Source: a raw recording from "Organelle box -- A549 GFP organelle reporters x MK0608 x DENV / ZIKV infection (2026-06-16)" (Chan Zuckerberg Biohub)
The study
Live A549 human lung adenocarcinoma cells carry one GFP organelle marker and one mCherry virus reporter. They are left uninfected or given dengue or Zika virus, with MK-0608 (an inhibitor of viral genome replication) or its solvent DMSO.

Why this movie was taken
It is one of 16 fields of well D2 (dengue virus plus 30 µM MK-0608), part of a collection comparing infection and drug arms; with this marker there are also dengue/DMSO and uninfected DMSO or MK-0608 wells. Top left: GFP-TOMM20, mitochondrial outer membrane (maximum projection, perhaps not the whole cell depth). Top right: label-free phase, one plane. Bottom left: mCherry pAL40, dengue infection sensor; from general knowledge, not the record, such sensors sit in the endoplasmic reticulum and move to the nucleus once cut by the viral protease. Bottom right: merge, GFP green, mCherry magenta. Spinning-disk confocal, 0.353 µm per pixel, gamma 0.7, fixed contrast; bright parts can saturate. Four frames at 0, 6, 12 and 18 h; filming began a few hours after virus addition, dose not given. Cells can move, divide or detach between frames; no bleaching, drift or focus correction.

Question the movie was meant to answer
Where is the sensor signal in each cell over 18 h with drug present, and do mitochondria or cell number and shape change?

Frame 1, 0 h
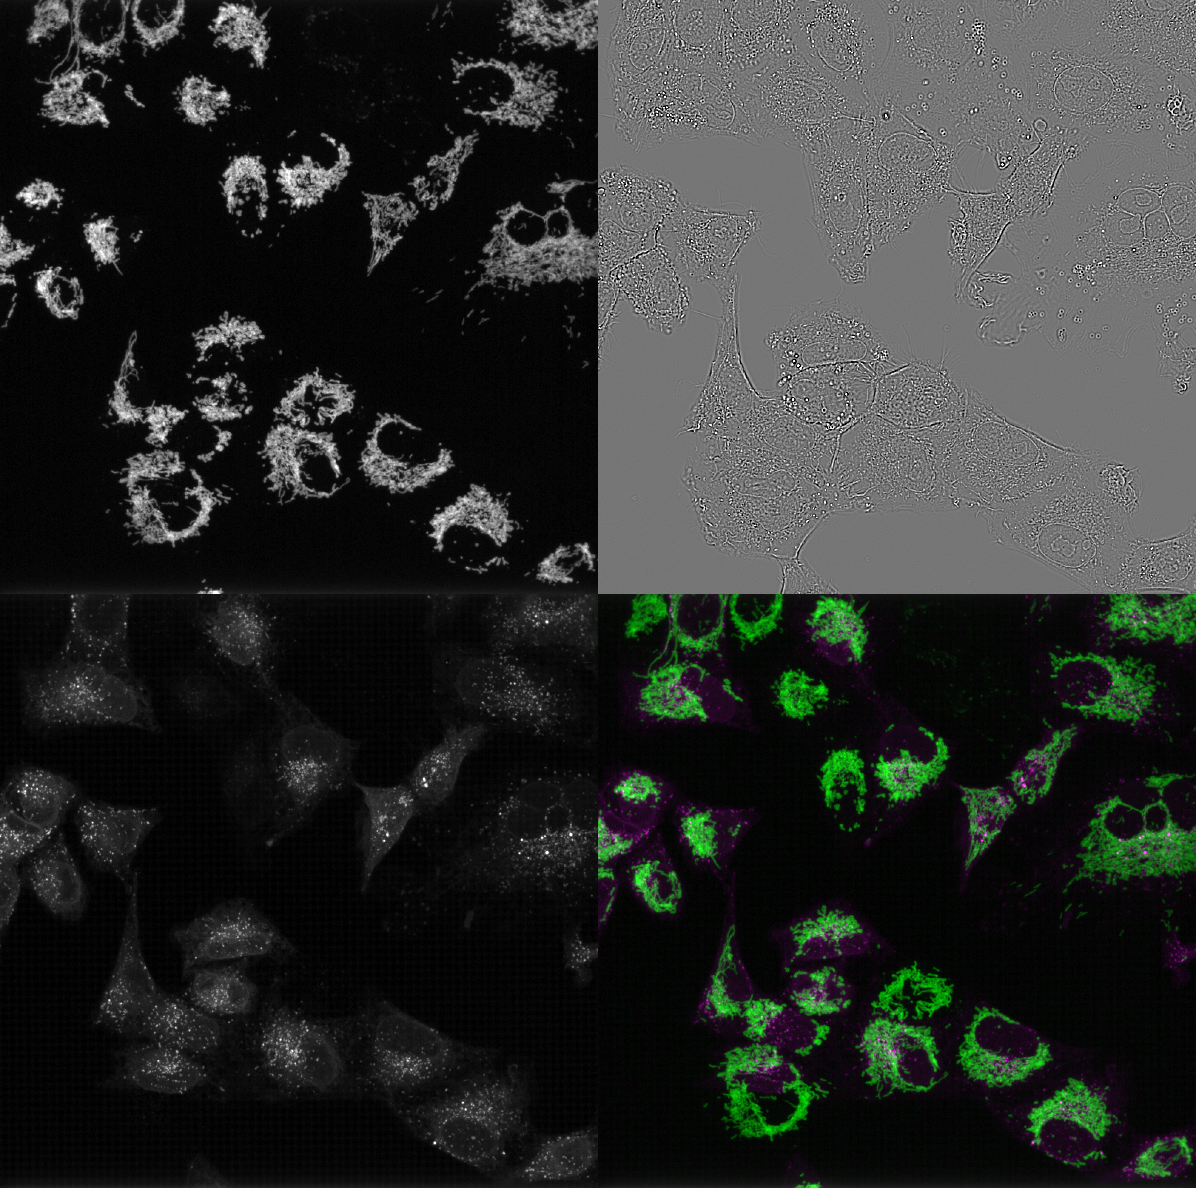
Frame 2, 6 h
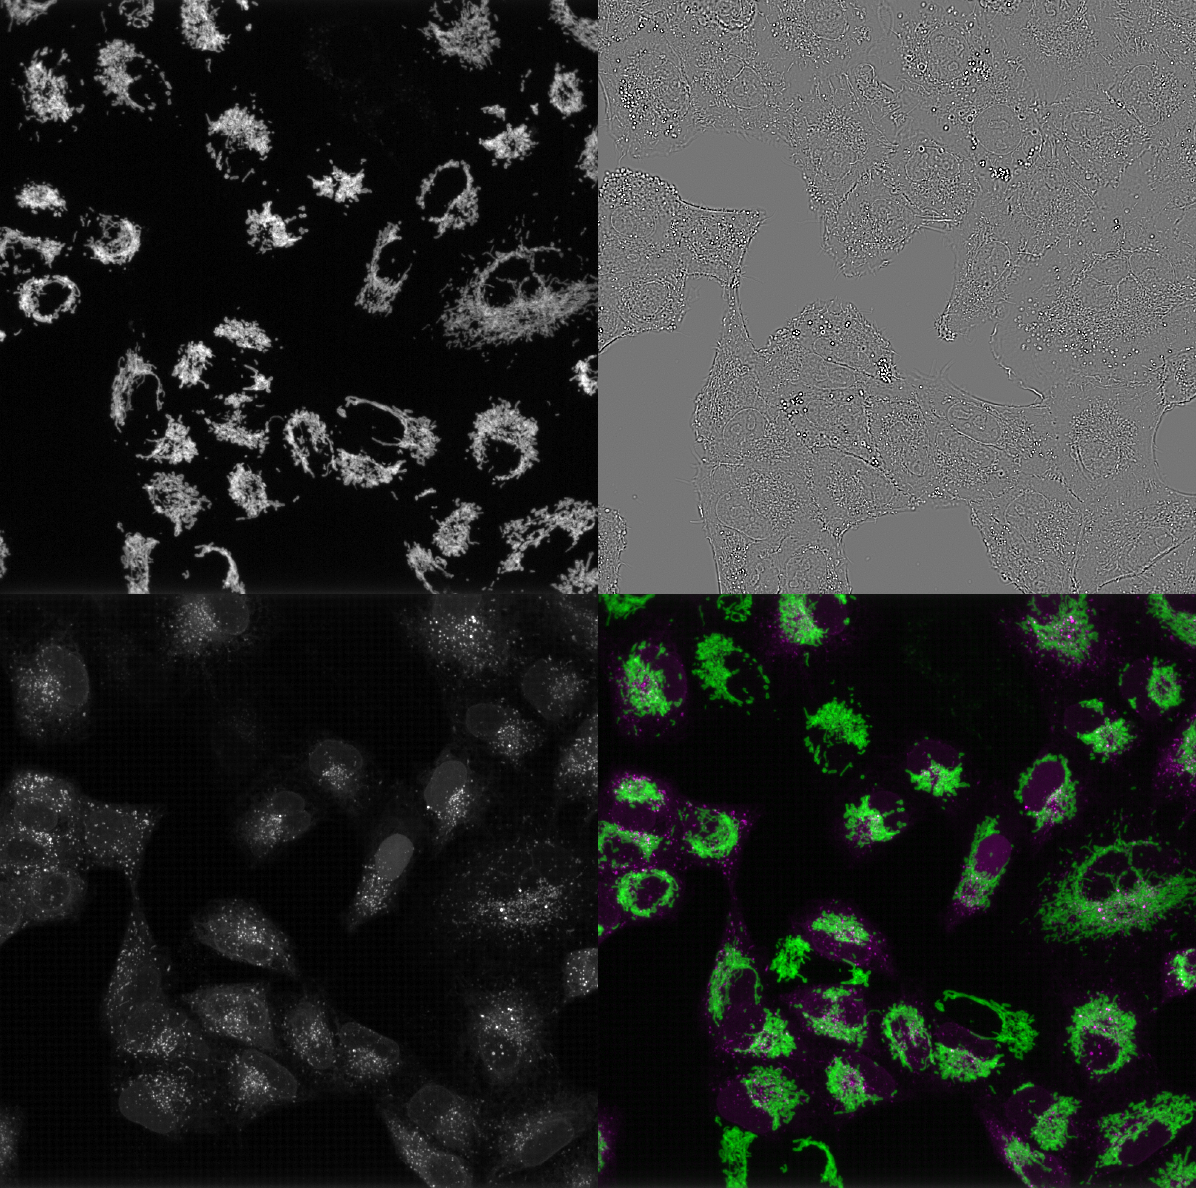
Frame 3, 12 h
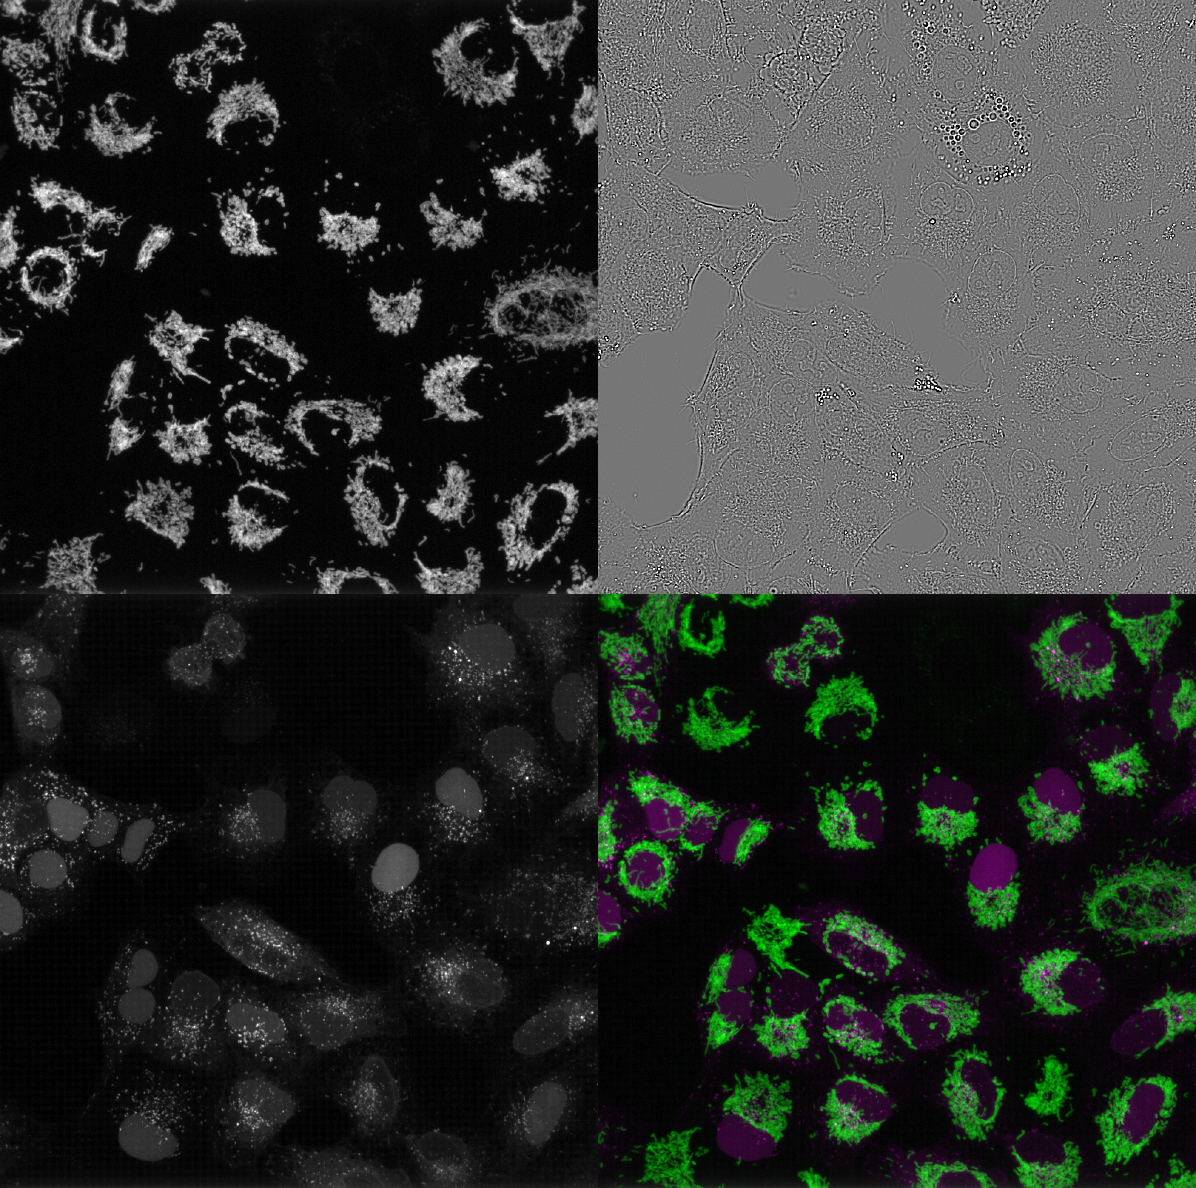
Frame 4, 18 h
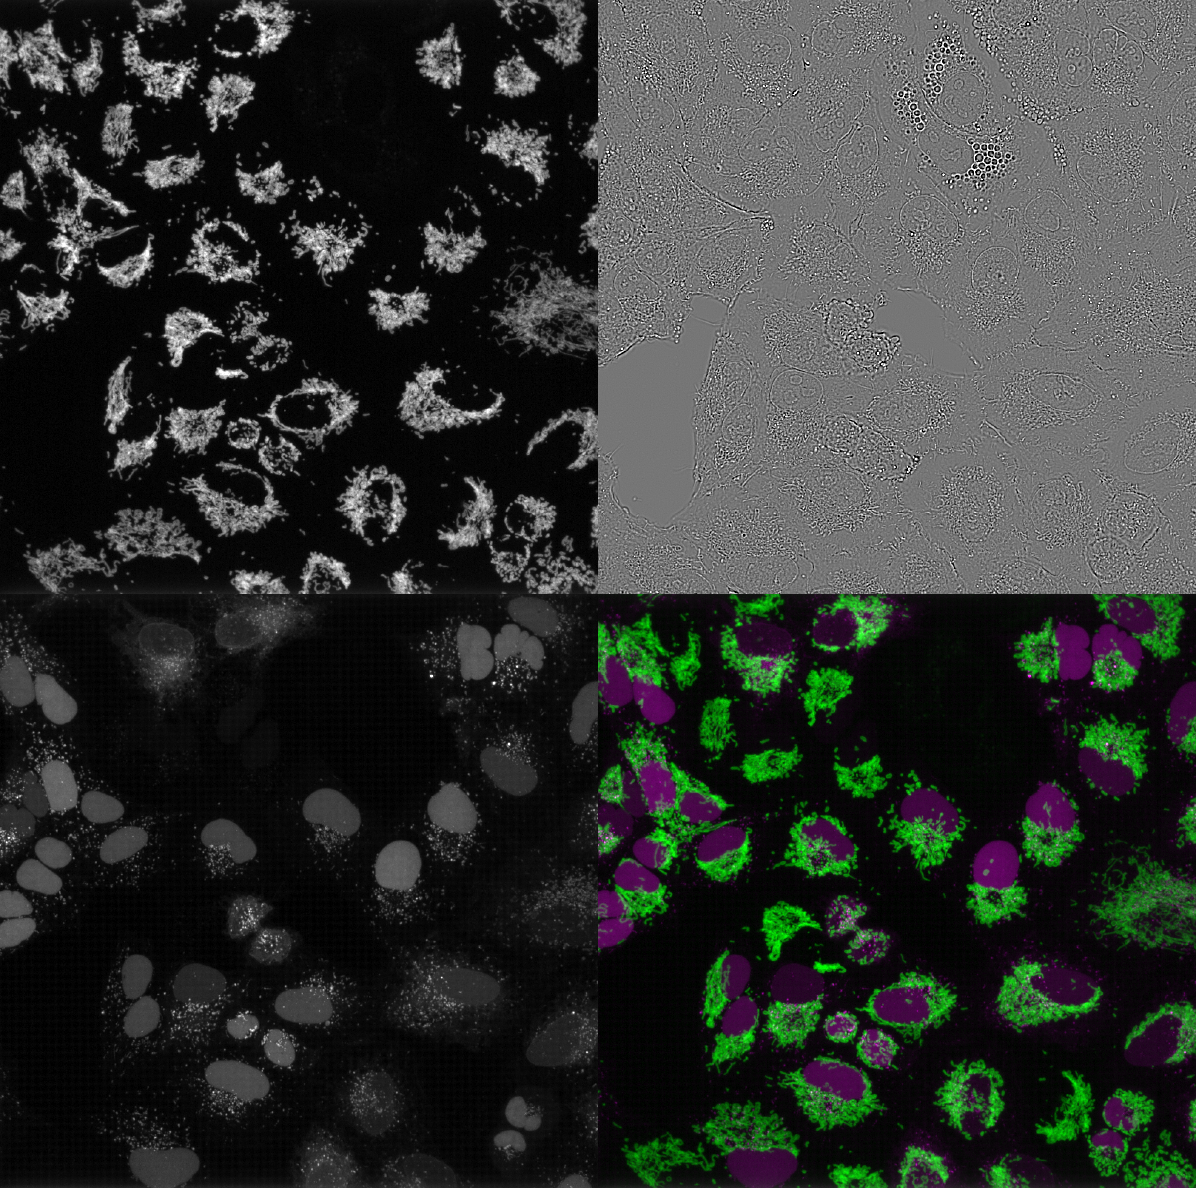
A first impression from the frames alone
Dengue sensor is released into most nuclei despite 30 µM of a viral polymerase inhibitor. Seen: no nucleus is clearly positive at 0 h, two are at 6 h, about half of scorable nuclei at 12 h, and about 32 of 41 at 18 h. The earlier notes record no filled nuclei in uninfected wells, with or without drug. Established: MK-0608 should block genome copying but not translation of incoming genomes. Inference: either input-genome translation makes enough protease for a cumulative reporter to register, or the block is incomplete. If the first holds, this sensor measures entry plus translation rather than replication, which changes how drug arms are read.

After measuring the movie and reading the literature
Dengue sensor fires late, despite polymerase drug
In lung cells given dengue virus plus a drug meant to stop the virus copying its genome, the infection sensor still moved into 56 of 80 scored nuclei by 18 hours, some 3 to 5 hours behind the one untreated infected well, and into none of 58 nuclei in uninfected wells.

Dengue's protease is made by translating the viral genome. Sensors of this type are held at the endoplasmic reticulum until the protease frees the fluorescent part to enter the nucleus (record's general-knowledge note; published equivalent). A drug that blocks genome copying might be expected to keep nuclei dark.

What could not be tested comes first: there is no uncleavable sensor, protease inhibitor, viral RNA measurement or dose series, and each arm is one well. The cause and source of the cutting are therefore inferred.

What is seen is clear. In the main movie, nuclei above a nucleus-to-cytoplasm ratio of 2 number 1/20, 5/23, 16/30 and 31/42 at 0, 6, 12 and 18 h, matching the first reader. A second field of the well gives 25/38 at 18 h. Uninfected wells give 0/31 with drug and 0/27 without. A measure that needs no hand-placed seeds agrees: diffuse cytoplasmic sensor falls to 48% of its start in both drug fields and does not fall in either uninfected field. Projection or display would affect uninfected cells equally.

The first reading lacked the vehicle arm. Infected cells without drug fill more: 84/96 against 28/60 at 12 h, and 53/60 against 56/80 at 18 h; their cytoplasmic sensor falls to 20-24%. Interpolation puts the drug well 3-5 h behind (1.4-7.2 h including counting error). At 6 h the main field alone is not distinguishably behind (5/23 against 21/67, p=0.44), though the second field is. A smaller virus dose in well D2 would look the same.

Two sources of protease remain. Copying may be slowed but not stopped, or incoming genomes may make enough protease for a sensor that sums its exposure. The curve does not separate them: both predict a delayed, rising signal. I lean to residual or late copying (about 50%) over input translation (about 35%), because published flavivirus EC50s of 5-15 µM leave 30 µM a modest excess; reported activity in A549 argues the other way.

The nearest paper I opened shows a related dengue protease sensor falling with dose of 2'-C-methyladenosine at 24 h, in bulk. What is left as new is the timing in single nuclei: filling was reduced and delayed rather than prevented in this well. That is ordinary for partial inhibition and a sensitive reporter. Its practical use is that yes/no scoring at 18 h (56/80 against 53/60) shows much less of the difference than at 12 h (28/60 against 84/96). Strand-specific RNA, a drug titration and replicate wells would decide the rest.

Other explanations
1. Incoming genomes alone make enough protease. For: delayed, shallower filling; cumulative sensor; at 6 h the main field is not distinguishably behind DMSO (5/23 vs 21/67, p=0.44), as equal early translation would predict. Against: D2_0 is behind at 6 h (1/23, p=0.01); nothing direct. About 35%.
2. Residual or late genome copying. For: signal still climbing at 18 h (median nuclear grey 73 to 137 and 80 to 142 from 12 to 18 h). Against: published potency; a cumulative sensor would also climb. About 50%.
3. Less virus, or different cells, in D2 than C2, with little drug effect. For: one well per arm, dose and drug timing unstated, field density and sensor brightness differ (start 26 and 47 vs 47 and 56). Against: nothing in the data. About 15%.
4. Drug or toxicity lets sensor into nuclei. Against: B2_0 0/31, no loss of cytoplasmic sensor over 18 h. <3% (drug alone); a drug-plus-virus effect is not tested.
5. Mixing at division. Against: uninfected cells also divide (small paired daughters) and 0/58 are filled. <3%.
6. Projection, averaging or display. Whether mCherry is a maximum projection is not stated; projection could lay sensor above or below the nucleus over it, but would do so in uninfected cells too (median ratio 0.74-0.83), and filled nuclei also lose the surrounding signal. Reduction in size blurs edges only. Gamma and contrast are fixed. The 6 h sampling limits timing, not existence. <2%.

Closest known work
Nearest: PMC5697845 (opened). A dengue-protease-activated sensor in cells infected at m.o.i. 5 then given 2'-C-methyladenosine, a close relative of MK-0608; signal at 24 h fell with dose. Same: protease-triggered sensor, related drug. Differs: bulk absorbance at one time, another sensor and cell line. Left as new: single-nucleus counts over time showing a delay, with most nuclei filled by 18 h.
PMC9640912 (opened): ER-anchored sensor enters nuclei from about 8 h, half-maximum about 14 h after infection, linear rise, none in mock. Passages read describe no antiviral.
PMC12928577 (opened): MK-0608 active on DENV2 antigen in A549 at 24 h, drug 2 h before MOI 2; the A549 dose table was not visible to me.
PMC4862633 (opened): MK-0608 on Zika in Vero, acting at the onset of RNA synthesis.
PMC7229856 (passages): NS5 can switch off translation of the viral genome.
PMC5850402 (passages): live Zika sensor; my word search found no polymerase-inhibitor test.

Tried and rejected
Automatic segmentation: flagged whole uninfected cells, discarded. My own first draft's claims that filling 'starts later' with drug and that its acceleration argues against input translation: withdrawn. At 6 h the main field does not differ from DMSO (5/23 vs 21/67, p=0.44); strict filling >3 at 6 h does not differ either (2/46 vs 9/67, p=0.19); and an accelerating curve fits both sources. My first lag of 5-7 h was replaced by the interpolated 3-5 h. 'Drug has no effect' is not supported at 12 h, though unequal wells cannot be excluded. Drug-only nuclear entry: rejected from B2_0. Literature searches found no single-cell timing under MK-0608.

